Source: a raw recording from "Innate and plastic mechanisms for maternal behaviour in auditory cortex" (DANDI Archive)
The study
Virgin female mice can learn to retrieve isolated, calling pups while co-housed with a mother and litter. The authors imaged calcium in excitatory or inhibitory neurons of the auditory cortex while playing pure tones, recorded pup calls, or calls morphed in tempo. They ask how much of the cortex's sensitivity to pup calls is innate, and how experience with pups and oxytocin shape it.

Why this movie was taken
It is one of many recordings made across animals, stages and sounds. Mouse NV21 (C57BL/6), co-housed and tested for retrieval every 12 hours, is at the first-retrieval stage. Half-octave pure tones were played; sound times are not stored, so no brightening can be tied to a tone. Two-photon imaging, one grey panel: a calcium indicator (type not recorded) in excitatory neurons, in vivo; a cell brightens as calcium rises with firing. The clip runs 59.14 s (232 frames, about 3.9 per second), from raw frames 210-443 of 1440. A 3-frame (0.8 s) running mean and light smoothing blur fast events. Contrast is fixed, gamma 0.7. Motion and bleaching are not corrected; scale is not recorded, and the picture may be rotated or mirrored. The excerpt was not chosen for its content and may be uneventful.

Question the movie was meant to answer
Which excitatory neurons, if any, change brightness while tones are played at this stage, and how?

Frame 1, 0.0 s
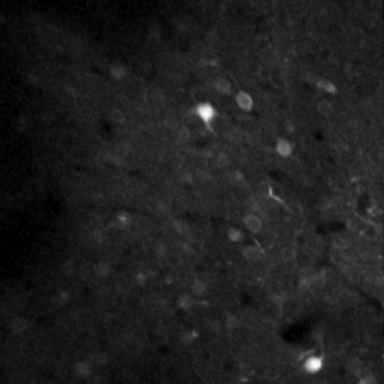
Excitatory neurons of the auditory cortex turn sound into spikes: tone-evoked input relayed through the thalamus and local circuits depolarises them, voltage-gated channels admit calcium with each spike, and the indicator brightens, then fades over roughly a second as calcium is cleared. Known responses in this cortex are sparse, each neuron preferring certain frequencies, with inhibition limiting its firing. The experiment asks which cells respond to pure tones in a virgin female that has just begun retrieving pups, a reference for how experience and oxytocin may reshape responses to pup calls.

At this moment, most labelled neurons sit at low fluorescence, consistent with little firing. Several show a dim ring around a darker centre, as expected when indicator fills the cytoplasm but is excluded from the nucleus; one of these, a moderately bright oval cell, extends a thin process, probably a dendrite. Two somata are far brighter, their nuclei indistinguishable, each with visible processes. They could be firing strongly, but heavy indicator expression or nuclear filling in a stressed cell would look the same; only change over time can separate these. A short branched dendrite crosses the plane, and unlabelled dark gaps between cells are probably blood vessels.

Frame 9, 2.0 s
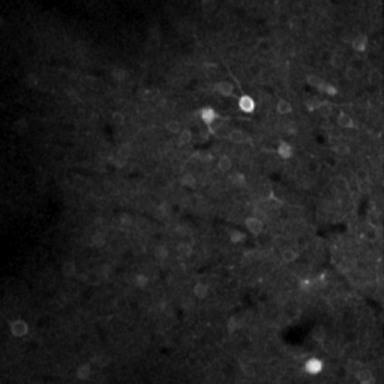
The oval neuron is probably firing while the tissue slides under the objective. Its cytoplasm brightens steadily from about 0.8 s into an intense ring around a darker nucleus, more than doubling by 2.0 s, while its dendrite becomes easier to trace. Spikes that admit calcium into soma and dendrite would do this. The field drifts sideways by roughly a sixth of a soma's width between 0.5 and 1.5 s and then stops, yet the oval neuron keeps brightening and the rounded neuron nearby stays steady, so a new slice alone is unlikely.

Other changes are ambiguous. The branched bright soma loses over a third of its brightness by about 1.3 s, and the short branched dendrite shrinks toward a small fork. Both begin with the drift, so refocusing and calcium clearance are hard to separate. My earlier remark that change over time would separate firing from heavy expression was too simple: it holds only while the plane stays put.

Faint rings appear at several separate sites right at 2.0 s, after the drift has ended, so a cytoplasmic calcium rise explains them better than a new depth.

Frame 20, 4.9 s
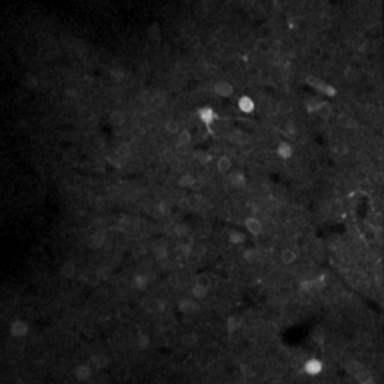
Several excitatory neurons raise calcium together in a brief shared event that peaks near 2.6 s. The neuron beside the oval cell, a ring-shaped neuron near one edge and a small soma at the opposite edge each brighten two- to threefold within a quarter second of one another, and the neuropil between them brightens too. All three then lose half their signal in about a second, as expected when a short spike burst is followed by calcium clearance. The field hardly moves and the rounded neuron stays steady, so refocusing is unlikely. Shared input could recruit these cells, and a tone is one possibility, but no sound time is known.

The oval neuron follows its own course: it peaks near 2.3 s, rises slightly again at 4.1 s, then fades slowly until cytoplasm and nucleus look almost equally bright.

Other activity is staggered. A small branched soma and separate dendrites light up from about 3.1 to 3.8 s and weaken, the branched bright soma flickers upward near 3.8 s, and by 4.9 s fine processes curve beside a dark vessel, perhaps dendrites of another active cell.

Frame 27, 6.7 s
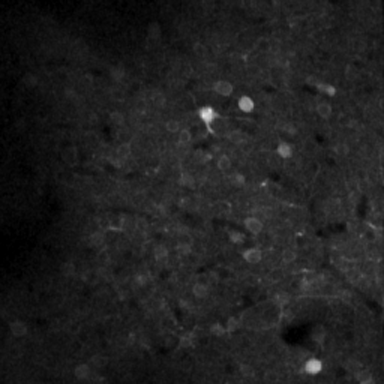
Dendrites and somata at separate sites become active in turn while the tissue stays nearly still. The processes beside the vessel fade by about 6.1 s, and a long, thin process elsewhere is clearest near 5.6 s and then weakens. The branched bright soma brightens by about half to a peak near 5.9 s and begins to fade, as expected from a burst. Sideways displacement stays below a tenth of a soma's width and vessels keep their outlines, so local calcium rises fit best, though a single plane cannot exclude small axial movement.

A broader wave of activity starts from about 6.4 s. Fine branches light up around the large dark vessel and across the nearby neuropil, a star-shaped cell brightens, and a small soma beside a larger, angular ring-shaped neuron brightens sharply while that neighbour stays nearly steady. Several cells rising together suggests shared input rather than independent bursts.

The oval neuron keeps recovering: its nucleus is now a little brighter than its cytoplasm, so the rim loses its signal before the nucleus does.

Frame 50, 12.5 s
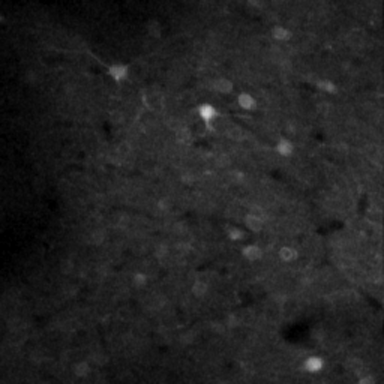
The population becomes active together near 7.2-7.7 s, the broadest event so far, before neurons fire separately again. The small soma beside the angular neuron, the star-shaped cell, dendritic spots beside a vessel and the neuropil peak near 7.2 s. The neuron beside the oval cell then lights up as a ring at 7.7 s, about 5 s after its first transient and with the same quick rise and one-second fall. The two edge neurons that joined it at 2.6 s hardly respond now, so the events recruit overlapping but different cells.

The branched bright soma probably fires a strong burst: it doubles between 8.2 and 9.2 s as thin dendrites radiate from it, then fades over a few seconds. Another small soma peaks near 9.0 s and loses half its signal within a second.

From about 11.3 s the tissue slides sideways by nearly a fifth of a soma's width, and faint rings blur. Meanwhile the neuron near the dark margin almost triples in brightness, its long dendrites and a separate fork appear, and the vessel beside it keeps its outline, so firing is likelier than refocusing alone. The small soma beside the angular neuron peaks again at 12.0 s, and a ring near it brightens next.

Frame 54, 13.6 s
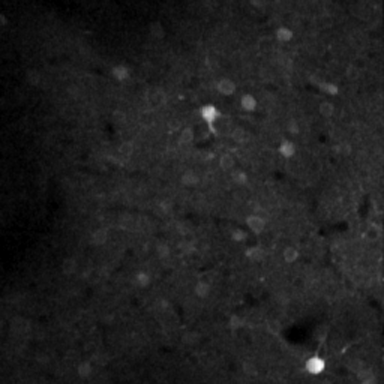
A third shared event peaks near 12.8 s while the tissue is still moving. The neuropil brightens again, the small ring neuron near the angular cell nearly doubles, and a remote round soma, barely visible before, rises about threefold by 13.1 s. The neuron beside the oval cell, active in the first two events, stays dim, so a different set responds. The events peak near 2.6, 7.7 and 12.8 s, about 5 s apart. Regularly presented sounds could produce that spacing, but three events prove little and sound times are unknown.

The neuron near the dark margin dims, its long dendrites vanishing before its soma. Thin dendrites generally clear calcium faster, so recovery from a burst fits, although the moving plane could contribute.

The bright soma beside the large vessel brightens by more than half from 12.8 s as several dendrites come into view. The vessel next to it keeps its outline, which favours a burst. Refocusing may still add to it, because the field swings back sideways at the same time.

The small ring neuron has a doubled outline until 12.8 s, probably from averaging across the movement, so its exact amplitude is unreliable.

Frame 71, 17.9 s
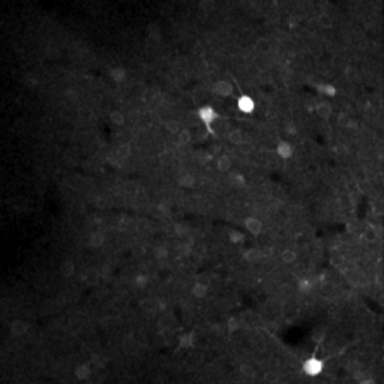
The oval neuron is probably firing a strong, prolonged burst, the clearest activity so far. Its cytoplasm brightens first as a ring at 14.3 s and intensifies by 15.1 s with two dendrites visible; from about 15.4 s the nucleus outshines it, and the soma remains intense at 17.9 s. The rounded neuron nearby hardly changes and landmarks hold steady after about 14.3 s, so refocusing cannot explain it. Calcium probably enters the cytoplasm with spikes and then spreads inward; in hippocampal neurons somatic calcium readily crosses the nuclear envelope [PMC1950097]. Display saturation exaggerates the filled nucleus at the end. The plateau suggests repeated spiking or slow clearance.

The bright soma beside the large vessel also brightens in steps, near 15.9 and 17.4 s, with its dendrites visible, reaching more than twice its level at 12.3 s. It is probably firing repeatedly. The branched soma shows smaller rises near 14.8 and 17.9 s.

The small ring neuron rises a second time at 14.3 s and then fades, and the star-shaped cell and vessel-side spots light up briefly near 14.6 s. The neurons active at 12.8 s fade, and no shared event follows near 17.9 s.

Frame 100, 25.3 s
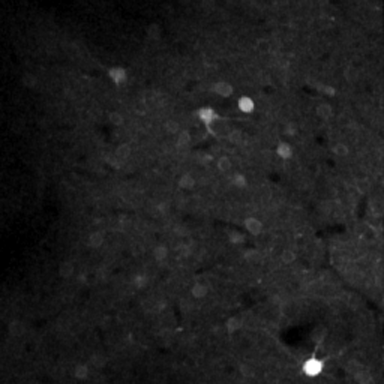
The bright soma beside the large vessel probably fires its clearest burst yet, while the oval neuron recovers in steps. The bright soma brightens by about a third between 22.5 and 23.6 s as three dendrites stand out, then the dendrites dim while the soma stays bright. Tissue and vessels are nearly still, so refocusing cannot be the main cause, and a burst at 13.6 s looks likelier too.

The oval neuron dims from 17.9 s and its dendrite has faded by 19.2 s, but its cytoplasm rises again by about a tenth near 23 s with the dendrite faintly back, before falling faster. Occasional spikes therefore probably prolong the decay, alongside slow nuclear clearance.

Short dendritic segments light up at scattered sites at 20.5 and 21.5 s and fade, and a small peripheral soma doubles at 21.0 s. The neuron near the dark margin then more than triples between 23.6 and 24.6 s, with long dendrites and the same separate fork that lit with it at 12.5 s. The fork is probably its own dendrite or belongs to a tightly coupled cell. By 25.3 s the dendrites have faded but the soma remains bright, as expected after a burst.

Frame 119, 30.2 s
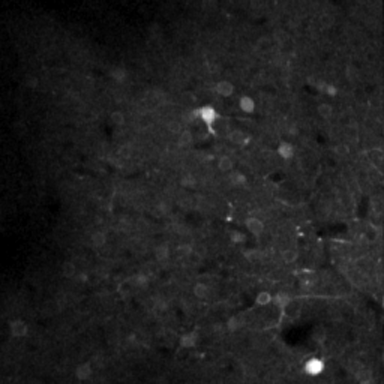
A group of dendrites and a star-shaped cell becomes active together twice. Paired spots and short segments beside a dark vessel light up near 26 s, fade within about a second and return at the same sites by 30.2 s. The star-shaped cell and a branched process near the large vessel brighten with them both times, as they did near 7 s, while nearby rings hold steady. They probably belong to one cell or to several sharing input; the spots are probably dendrites crossing the plane.

A small peripheral soma shows the largest transient here, more than tripling by 26.6 s and halving about a second later. A weak shared event follows at 28.2 s, when the remote round soma and the small ring neuron rise modestly, three steps of about 5 s after 12.8 s. Another dendrite with a bright spot at its base appears at 29.4 s, then its branch fades. By 30.2 s a small neuron near the large vessel brightens as a ring.

The branched soma rises by about half near 26.4 and 28.9 s with its thin dendrites visible each time, so firing fits better than refocusing. A lobe beside it lights up on its own near 26 s. The oval neuron and the neuron near the dark margin keep dimming.

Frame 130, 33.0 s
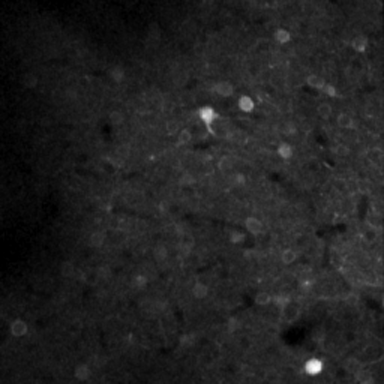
The oval neuron is probably firing again, its third distinct burst. Its soma brightens from about 30.7 s, cytoplasm first, peaks near 31.7-32.0 s at nearly twice its starting level, and is slightly dimmer by 33.0 s. The rounded neuron changes little and the field is almost motionless, so refocusing is unlikely. The cytoplasm leads, as in the burst from 14.3 s, as expected if spikes admit calcium there before it reaches the nucleus.

Other activity is staggered. The ring neuron near the large vessel peaks near 30.5 s and fades over the next two seconds. The paired spots beside the dark vessel fade by 31.7 s, a bright spot below the branched soma flares at 30.7 s and is nearly gone by 32.5 s, and a short process near the dark margin peaks around 31.7 s.

From about 32.5 s a new shared event begins. The remote round soma, both edge neurons and other rings brighten together at distant sites, and the neuropil rises, while the tissue stays still. Synchronous calcium entry explains this better than a depth shift. The branched process by the large vessel dims meanwhile, as expected several seconds after its own activity near 30 s.

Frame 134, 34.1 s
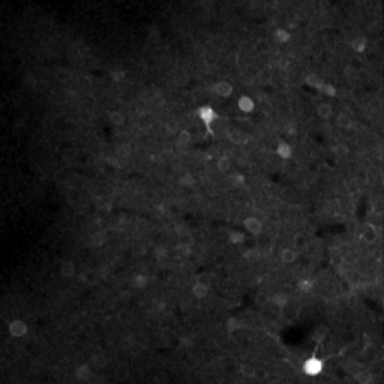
The shared event peaks near 33.3 s and then clears. The remote round soma and both edge neurons reach two and a half to three times their resting brightness within a quarter second of one another, and all are falling by 34.1 s, losing half their signal in about a second; the neuropil falls with them. The field hardly moves sideways and the large vessel keeps its outline. Smaller vessels look less sharp only near the peak, when the surrounding neuropil is brightest, although a brief twitch could contribute.

The active set overlaps earlier ones. The edge neurons fired together at 2.6 s and the remote soma at 13.1 s, whereas the neuron beside the oval cell, strong at 2.6 and 7.7 s, responds only weakly. The peak falls four steps of about 5 s after 12.8 s, which again would suit a regular stimulus with varying content.

The bright soma beside the large vessel starts another burst: it brightens by about a third from 33.3 s, and its radiating dendrites emerge as they did at 23.6 s. The oval neuron dims, its cytoplasm and nucleus nearly uniform, consistent with recovery from its burst.

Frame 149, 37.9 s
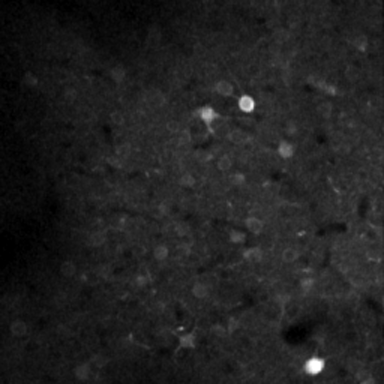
The oval neuron probably fires a fourth burst. Its soma first dims from 34.1 to about 35.8 s, as expected if calcium from the burst near 32 s is being cleared, then stays low until about 36.4 s. By 37.4 s its cytoplasm has become an intense ring, still bright at 37.9 s, with two thin processes in view. The nucleus brightens less, the same cytoplasm-first pattern as before, while the rounded neuron beside it shows no matching rise.

Within the same second, the star-shaped cell, short dendrites and the paired spots beside the dark vessel light up at separate sites. They are the same structures that brightened together near 7, 26 and 30 s, so this is probably one recurring group with shared input. No tone can be assigned to it.

The bright soma beside the large vessel loses its dendrites between 34.8 and 36.6 s, while its soma dims only slightly. Thin dendrites generally clear calcium faster than a soma, so this supports the burst suggested at 34.1 s. A small sideways drift near 35-36 s could add to the change.

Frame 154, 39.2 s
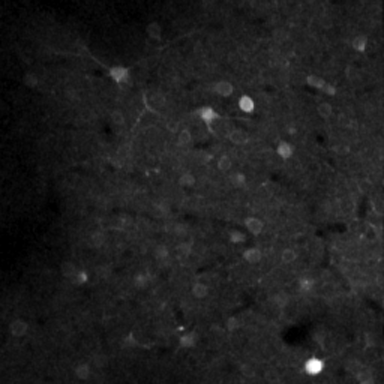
Another shared event peaks at 38.4 s, and the neuron near the dark margin fires just after it. The small soma at the far edge more than doubles and peaks at 38.4 s together with the neuropil, about 5 s after the event at 33.3 s and with the same quick rise and decay, then weakens.

The neuron near the dark margin is barely visible until 38.7 s, then brightens strongly through 39.2 s as long dendrites emerge and the separate fork lights up with it. This is their third joint appearance, after 12.5 and 24.6 s, so the fork is probably its own dendrite or that of a closely coupled cell. The field is almost still, so a returning plane is an unlikely explanation.

A small peripheral soma on the opposite side, the one that flared at 26.6 s, brightens from 38.7 s and stays bright. The star-shaped cell peaks at 38.1 s and then loses its arms as its calcium clears. These later and earlier peaks show local activity overlapping the shared event.

The oval neuron is coming off its fourth burst: its ring dims from about 38.4 s, its dendrites fade, and nucleus and cytoplasm become nearly equal, as expected from calcium clearance.

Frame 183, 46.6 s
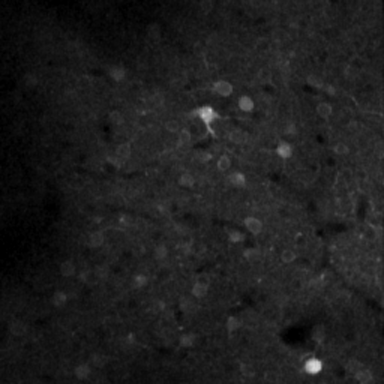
The network goes quiet after the burst near 39 s, and several neurons recover at different rates. The long dendrites of the neuron near the dark margin and the separate fork disappear by 40.5 s, while its soma fades until about 43 s. Most rings and vessels stay in place, so calcium clearance, fastest in thin dendrites, explains this well. No shared event appears near 43.5 s.

The oval neuron dims to 46.6 s, with slight shoulders near 42 and 44 s, ending as a uniformly filled soma. Its recovery over several seconds is much longer than the roughly one second I first gave and slower than in the ring neurons; slow nuclear clearance, buffering by abundant indicator, or residual spikes could explain it.

Around 45.6 s, scattered activity returns while the tissue holds still. A lobe beside the branched soma more than doubles while the soma's core stays dim, then fades; the core and its lower process brighten afterwards, by 46.6 s. This separate timing suggests that an overlapping neighbour or dendrite is active, not a depth shift. A small peripheral soma triples by 45.8 s and fades, a long process with a bright spot appears, and the star-shaped cell and vessel-side spots flicker together again.

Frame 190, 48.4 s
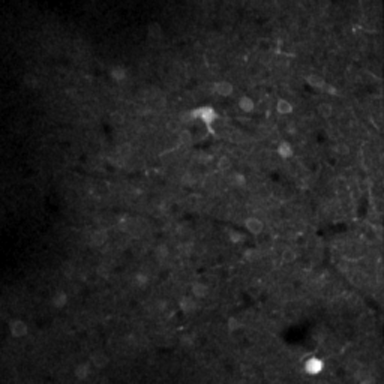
The neuron beside the oval cell begins another brief burst, on the side away from the branched soma, as a new shared event starts. It rests until 47.9 s, appears as a faint ring at 48.1 s and is a clear ring around a dark nucleus by 48.4 s, more than doubled in brightness. This is the neuron that fired at 2.6 and 7.7 s, at the same site and with the same rise. The neuropil brightens too, and short dendritic segments and a forked dendrite farther away emerge almost together. The field is still throughout, so cytoplasmic calcium entry explains this better than refocusing. The event comes about two 5 s steps after 38.4 s.

The lobe beside the branched soma lights up again at 48.1 s, once more without a matching rise in the core, which had brightened earlier, near 47.1 s. The bright soma beside the large vessel begins to brighten from about 47 s.

Two briefer events precede these: a pair of dendritic spots beside a small vessel flares at 47.6-47.9 s and weakens, and the small neuron beside the angular one brightens at 47.6 s and fades. The oval neuron stays uniformly filled and dims further.

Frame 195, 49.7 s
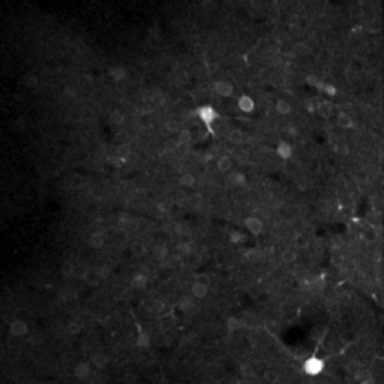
The oval neuron probably begins a fifth burst as the shared event clears around it. It stays dim and filled through 49.2 s, then its cytoplasm brightens at 49.4 s and forms an intense ring by 49.7 s, with a thin process faintly visible. The rounded neuron beside it hardly brightens and the field is still, so calcium entry with spikes fits far better than a new slice.

The neuron beside the oval cell peaks at 48.6 s and loses about half its signal within a second, as it did after its transients at 2.6 and 7.7 s. The distant fork vanishes over the same time. This is the quick rise and smooth fall of a calcium transient, and it supports my view at 48.4 s that this cell was firing.

The bright soma beside the large vessel brightens by about a quarter from 48.6 to 49.7 s and its radiating dendrites reappear, as in its bursts at 23.6 and 34.1 s. The lobe beside the branched soma fades while the core brightens a little.

Dendritic spots beside another vessel flare from 48.9 s and persist. They lie at different sites from the pair that accompanied the star-shaped cell, so they are probably another cell's dendrites.

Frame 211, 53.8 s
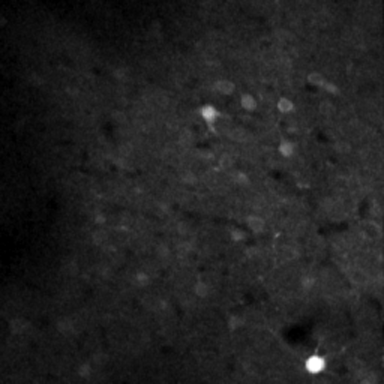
The oval neuron recovers from its fifth burst while the tissue is steady, then the cortex moves as another shared event begins. Its ring dims from about 50.4 s, and nucleus and cytoplasm look nearly equal by 52.5 s. Calcium clearance from the cytoplasm, with slower nuclear loss, fits this well. The dendritic spots that flared at 48.9 s are much weaker by 50.4 s, so they fade faster than the soma, as thin processes generally do.

From about 52 s the field slides sideways by roughly a sixth of a soma's width. Long thin processes and short segments far from the oval neuron appear at 52.5-53.0 s, and the bright soma beside the large vessel brightens again with strong dendrites. Activity or a new depth could contribute to both. The branched soma loses about a third of its brightness and blurs in step with the movement, which probably reflects refocusing.

The neuron beside the oval cell rises again from 53.0 s and is near its peak by 53.8 s, about 5 s after its last transient and to the same brightness as at 2.6, 7.7 and 48.6 s, when the tissue was still. That match favours firing over refocusing.

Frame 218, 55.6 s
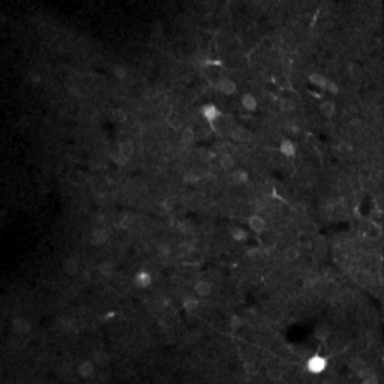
The shared event peaks near 54 s and clears while the tissue is still drifting. The neuron beside the oval cell falls to about half its peak within a second and is nearly at rest by 55.6 s, the same time course as after 48.6 s, when the tissue was still. Calcium clearance therefore explains its fading, and firing explains its repeated appearance better than a plane that comes and goes.

A forked dendrite lights up from 54.3 s and stays bright. It lies where the short branched dendrite crossed the plane at the start of the clip, and not at the fork seen at 48.4 s. A horizontal process near the rounded neuron, also visible at the start, strengthens over the same period. The tissue was displaced in a similar way then, so a particular depth may help reveal both, with calcium adding to their brightness. A distant short segment peaks around 54.8-55.0 s and weakens independently.

A small soma far from these cells, the one that fired near 9 s, stays dim until 55.0 s and then doubles by about 55.6 s, after most of the movement. It is probably firing again, and not as part of the shared event. The oval neuron stays uniformly filled, with no sixth burst.

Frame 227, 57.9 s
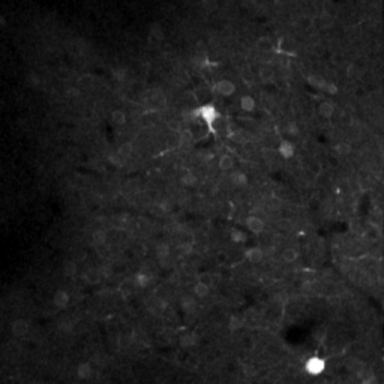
The branched soma probably fires a strong burst as activity from 55 s clears. It rises by more than half from about 56.6 to 57.9 s, its lower process brightens and thin dendrites radiate from it, as in its burst at 9.2 s. The lobe on one side lights up as well; it has been active without the core before, so it is probably an overlapping neighbour or dendrite. The tissue drifts slowly back toward its usual position meanwhile, so a small depth change may contribute.

The distant small soma peaks at 55.8 s and loses half its signal within a second, and the forked dendrite dims in place until it is faint by about 57.9 s. The soma's smooth loss fits calcium clearance. The fork dims as the drift reverses, so refocusing could share in its fading. The small soma beside the angular neuron brightens near 57.1 s and weakens by 57.9 s, a brief burst.

By 57.9 s the fork last seen at 48.4 s reappears, a small peripheral soma brightens, and the paired spots beside the dark vessel light up at their usual sites, so several local groups are active at once. The oval neuron shows no sixth burst.

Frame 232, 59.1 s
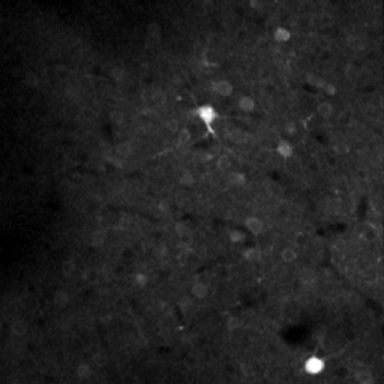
The remote round soma probably fires again as the clip ends. It first shows as a faint disc near 58.4 s and brightens steadily to 59.1 s, reaching the level of its transients at 13.1 and 33.3 s. The timing is again about 5 s after the last shared event, which peaked near 54 s. The clip stops before any decay can confirm calcium clearance, and the tissue is still finishing its drift.

The fork near that soma fades as it brightens. The fork lit up near 8.5 and 48.4 s while the soma stayed nearly dark, so it is probably another cell's dendrite, and the exchange need not mean the plane has moved.

The branched soma stays bright, still near its burst peak, and a thin upper process appears while the lobe beside it weakens. The dendritic spots beside the dark vessel fade, and another small fork emerges by 58.9 s.

Across the clip, the oval neuron's five cytoplasm-first bursts are the strongest firing, but they follow no common rhythm. The ring neurons' brief transients keep an interval of about 5 s or its multiples, which makes them the better candidates for tone responses; without sound times, neither can be assigned.

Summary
In auditory cortex, excitatory neurons turn synaptic input into spikes. Calcium enters with the spikes, so the indicator brightens and then fades as calcium is cleared. Two kinds of activity overlap here. The first is brief and shared: scattered ring neurons and the neuropil brighten together near 2.6, 7.4, 12.8, 33.3, 38.4, 48.6 and 54 s, weakly near 28.2 s, and not near 17.9, 23 or 43.5 s. The somata rise within a second and halve in about another, and each event recruits a different subset. The second follows no common rhythm. The oval neuron fires five bursts, from about 0.8, 14.3, 31, 37 and 49.4 s, its cytoplasm usually brightening before its nucleus, with decays of several seconds. The bright soma beside the large vessel brightens in steps near 13.5, 15.9, 17.4, 23.6, 34, 49 and 53 s, usually with dendrites in view. The branched soma fires near 9, 26, 29 and 58 s, and the neuron near the dark margin near 12.5, 24.6 and 39.4 s with the same fork. The tissue slid sideways at 0.5–1.5, 11–14 and 52–59 s, with a smaller drift near 35–36 s. Elsewhere it was nearly still, so most changes are better read as calcium than as a new depth.

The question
Partly answered. Many neurons change brightness, but none can be assigned to a tone without sound times. The best candidates are the cells that join the shared events. The ring neuron beside the oval cell fires at 2.6, 7.7, 48.6 and 54.0 s, the edge neurons at 2.6 and 33.3 s (one also at 38.4 s), and the remote round soma at 13.1 and 33.3 s, rising again at 59.1 s. Neighbours preferring different frequencies are known in this cortex [PMC7269667], and repeats of one sound can recruit different ensembles [PMC12685297], so changing subsets would suit tones. The oval neuron is the strongest signal but a weaker tone candidate, because its bursts fall at varied times. A brief twitch at the shared events cannot be excluded, because small vessels lose sharpness for under a second, but the cells decay for longer than that. One animal and stage cannot reveal an effect of experience.

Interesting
1. The seven largest shared events fit a spacing of 5.12 s, or its multiples, to within about a quarter second; about 39% of local transients fall within one frame of that rhythm, against 15% expected by chance. Regular tones could cause this, and the silent steps could be frequencies these cells ignore. The pattern was found after looking, and two other tone recordings do not share this period. Moderate confidence in the rhythm, low in its cause. Aligning the full recording to logged tones would test it.

2. The paired spots beside a dark vessel and a star-shaped cell brighten together near 7, 14.6, 26, 30.5, 37.6, 45.6 and, for the spots, 57.9 s, mostly off the 5 s rhythm. They probably belong to one cell or a group with shared input. Moderate confidence. Tracing them in a depth stack would test this.

3. The oval neuron's nucleus stays bright for seconds after its cytoplasm dims. In hippocampal neurons somatic calcium readily enters the nucleus [PMC1950097], and slow nuclear clearance or indicator there would prolong the signal. Moderate confidence. A nucleus-excluded indicator would separate these.

